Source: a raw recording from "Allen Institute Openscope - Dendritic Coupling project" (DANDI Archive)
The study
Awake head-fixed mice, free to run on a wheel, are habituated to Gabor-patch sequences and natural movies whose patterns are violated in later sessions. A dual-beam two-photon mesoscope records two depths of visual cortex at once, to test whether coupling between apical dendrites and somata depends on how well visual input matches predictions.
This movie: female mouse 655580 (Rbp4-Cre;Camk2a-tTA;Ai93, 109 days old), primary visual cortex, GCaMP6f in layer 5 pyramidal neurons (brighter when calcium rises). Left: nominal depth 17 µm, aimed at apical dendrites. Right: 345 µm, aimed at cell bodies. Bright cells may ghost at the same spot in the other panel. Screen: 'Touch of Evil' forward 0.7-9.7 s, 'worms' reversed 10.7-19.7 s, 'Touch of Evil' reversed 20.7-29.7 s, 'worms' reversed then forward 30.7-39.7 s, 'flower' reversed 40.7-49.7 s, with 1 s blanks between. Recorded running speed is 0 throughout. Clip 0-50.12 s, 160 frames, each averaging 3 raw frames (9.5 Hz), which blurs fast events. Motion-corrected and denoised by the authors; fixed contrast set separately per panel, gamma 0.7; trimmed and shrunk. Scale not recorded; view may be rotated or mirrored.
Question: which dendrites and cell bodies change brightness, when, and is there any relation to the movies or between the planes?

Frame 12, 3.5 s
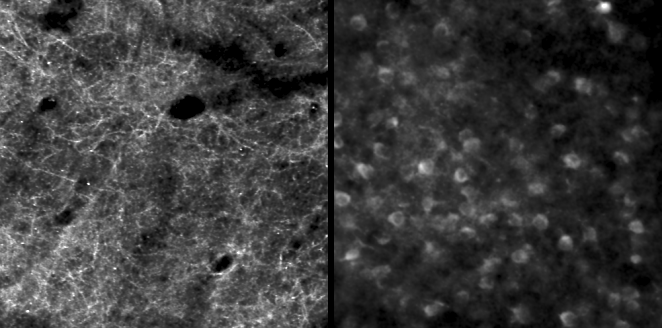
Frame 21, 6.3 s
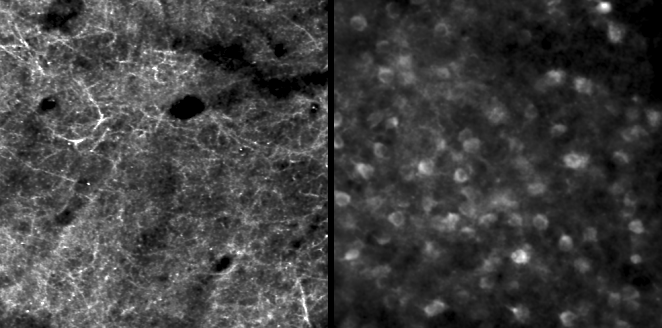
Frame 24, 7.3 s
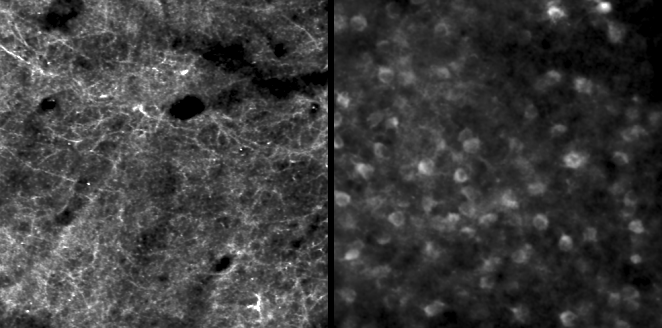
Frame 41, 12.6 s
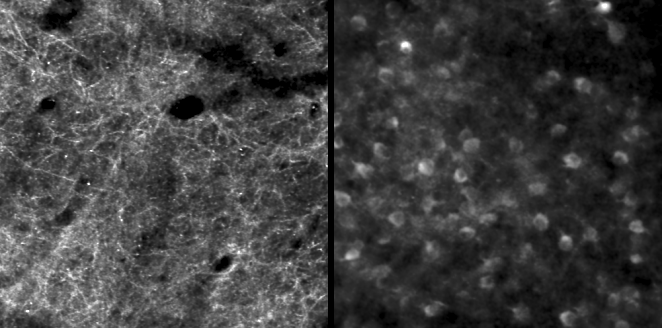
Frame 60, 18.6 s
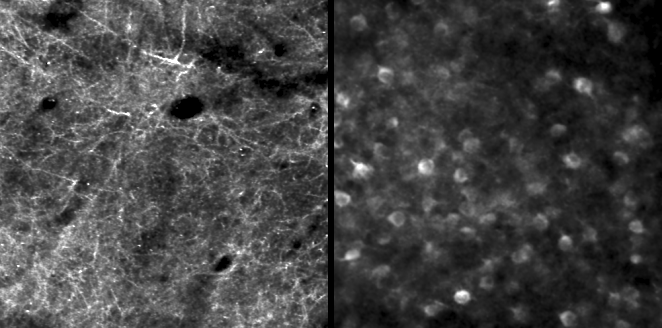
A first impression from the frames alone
Somatic activity repeats in the original order although the second clip is listed as reversed. Frames and notes: four somata fire together at 2.2 and 22.1 s, others at 6.3 and 26.2 s and at 8.8 and 28.7-29.0 s; the notes count 11 of 28 first-clip events recurring about 20 s later in the same cell, against at most five at other delays. Knowledge: V1 neurons give sparse, timed responses to natural movies. Inference: cells locked to scene content should reverse their order, so these may follow time since onset, direction-invariant features such as global brightness shared by both playbacks, or a slow 20 s rhythm; the listed direction could also be wrong. In a study of violated expectations, an order code that survives reversal would be notable.

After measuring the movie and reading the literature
Cells fire alike in forward and 'reversed' clips
In one mouse, 15 of 33 bursts of cell activity during a film clip labelled forward came back in the same cells at the same moments of a clip labelled reversed 20 seconds later, most simply because both clips really played the same way, which the stimulus file could confirm.

The test that would settle this, reading the stimulus file, could not be run. What follows separates the repeat, which is seen, from its cause, which is not.

Layer 5 cells in mouse V1 answer a film clip with rare, brief, timed bursts. If a clip plays backwards, cells tied to scene content should fire in roughly reversed order. Here they did not. Of 33 events in the first 'Touch of Evil' block, 15 recur in the same unit 19.9 s later, in 12 units and 10 distinct frames; 18 do not. The median over lags is 2. Rolling the block, swapping cell identities or rolling single cells never reached the observed score of 16 (maxima 6, 8, 11).

The match is strongest early (6 of 10 events, four in one frame) and thin late (2 of 6, within chance alone). Mirror alignment is weaker overall, but 3-4 of 12 mid-clip events match that way too. Tiles that need no cell picking agree in both halves and both planes, yet are weak in the two middle pieces. Shallow-plane ROIs show no same-order match, and one dendritic tree fired in mirrored order. Crosstalk may help the shallow tiles.

Averaging three frames blurs timing to about 0.3 s but cannot create a 20 s repeat. Frames 20 s apart are not copies, and motion and saturation are negligible. The excerpt matters more: it holds just one such pair of clips, so no trial-to-trial estimate is possible.

A general clock is unlikely: different clips 10 s apart share 1 of 34 or 1 of 37 events. A 20 s rhythm is unlikely: lag 40 gives 0 of 33. Within this recording, 'worms' events repeat while both labels say reversed (6 of 18, p 0.001) and stop when one says forward (0 of 19; Fisher p 0.008). The cells therefore seem to follow order, and Touch of Evil behaves like a matched pair. I infer a wrong direction label at about 60%. Against this, the 'worms' labels look right. In another mouse, alignment across a labelled change of direction is seen in the shallow plane (0 of 99 lags as high) but not significantly in the deep plane (7 of 99). Shared features of both directions (17%) and a genuine reversal-proof order (about 12-15%) remain open.

Precise sparse timing to this film is known in mouse V1 (PMC8397750). Nothing new stands unless the label is right.

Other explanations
1. A clip-specific order code or recall that truly survives reversal (about 15%). Untested without the stimulus file. For: matches in both halves. Against: a reversed clip begins with different frames, so there is no shared cue; 'worms' repeats stop at the labelled switch (0 of 19).
2. Features common to both directions: time-symmetric content, onset and offset transients (about 17%). For: the strongest matches are early (6 of 10, with 4 in one frame), mid-clip tiles are weak, and 3-4 of 12 mid-clip events also match in mirror. Against: 7 of 18 events at 2.5-7.5 s after onset... and later still match same-order (3 of 6, 5 of 12), and symmetry alone should give as many mirror as same-order matches (3-6 against 15).
3. General elapsed-time code (about 3%). Against: lag 10 between different clips gives 1 of 34 and 1 of 37.
4. Slow 20 s rhythm or arousal (about 3%). Against: lag 40 gives 0 of 33; 0 of 19 in the second 'worms' half. For caution: a z of 3-4 at an unrelated lag occurs in rec_15984880.
5. Chance, motion, display or denoising (about 2%). Against: checks.

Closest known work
Nearest: PMC8397750 (opened, keyword passages): mouse V1 cells fire in sparse episodes at precise times to a repeated Touch of Evil clip. Same: film and timed repeats in the same cells. Differs: identical repeats; the passages show no reversed playback. What is left as new: only the match under a 'reversed' label, and only if that label is right.
PMC10619982 (opened, keyword passages): movie-fields for Touch of Evil in visual areas, surviving a fixed scrambled sequence. Differs: spikes, scrambled rather than reversed order.
PMC10849505 (opened, keyword passages): V1 sequence learning, no obvious gain in decoding elapsed time. Differs: short grating sequences, L2/3.
PMC12696618 (opened, keyword passages): ABCD training tested with DCBA; plasticity only partly order-specific. Differs: ACC evoked potentials.
PMC10860604 (opened, keyword passages): related two-compartment design. Differs: no natural movies in the passages.
PMC6974354 (abstract seen only): L5 soma-tuft coupling.

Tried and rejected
- Dendritic mirror order: the shallow ROI score was 0.195 reversed against 0.02 same-order, carried mainly by one tree (frames 20-22, then 77-79). Tiles of the whole shallow plane favour the same order. Kept as a single contrary event, not as a pattern.
- Same field on day 114 to find the true direction: fields register (0.75 deep), but the running mouse's slow co-fluctuation also matched unrelated clips. Inconclusive.
- 27.7 s lag peak in rec_15984880 (z 3.4 deep, 4.1 shallow): fits no block spacing, so the single z values of 2-3 from tiles are weak alone.
- Touch of Evil forward against reversed-then-forward in rec_15985144: 0-2 coincidences, too few to calibrate.
- 'Worms' repeat in the shallow plane of this movie: not found.

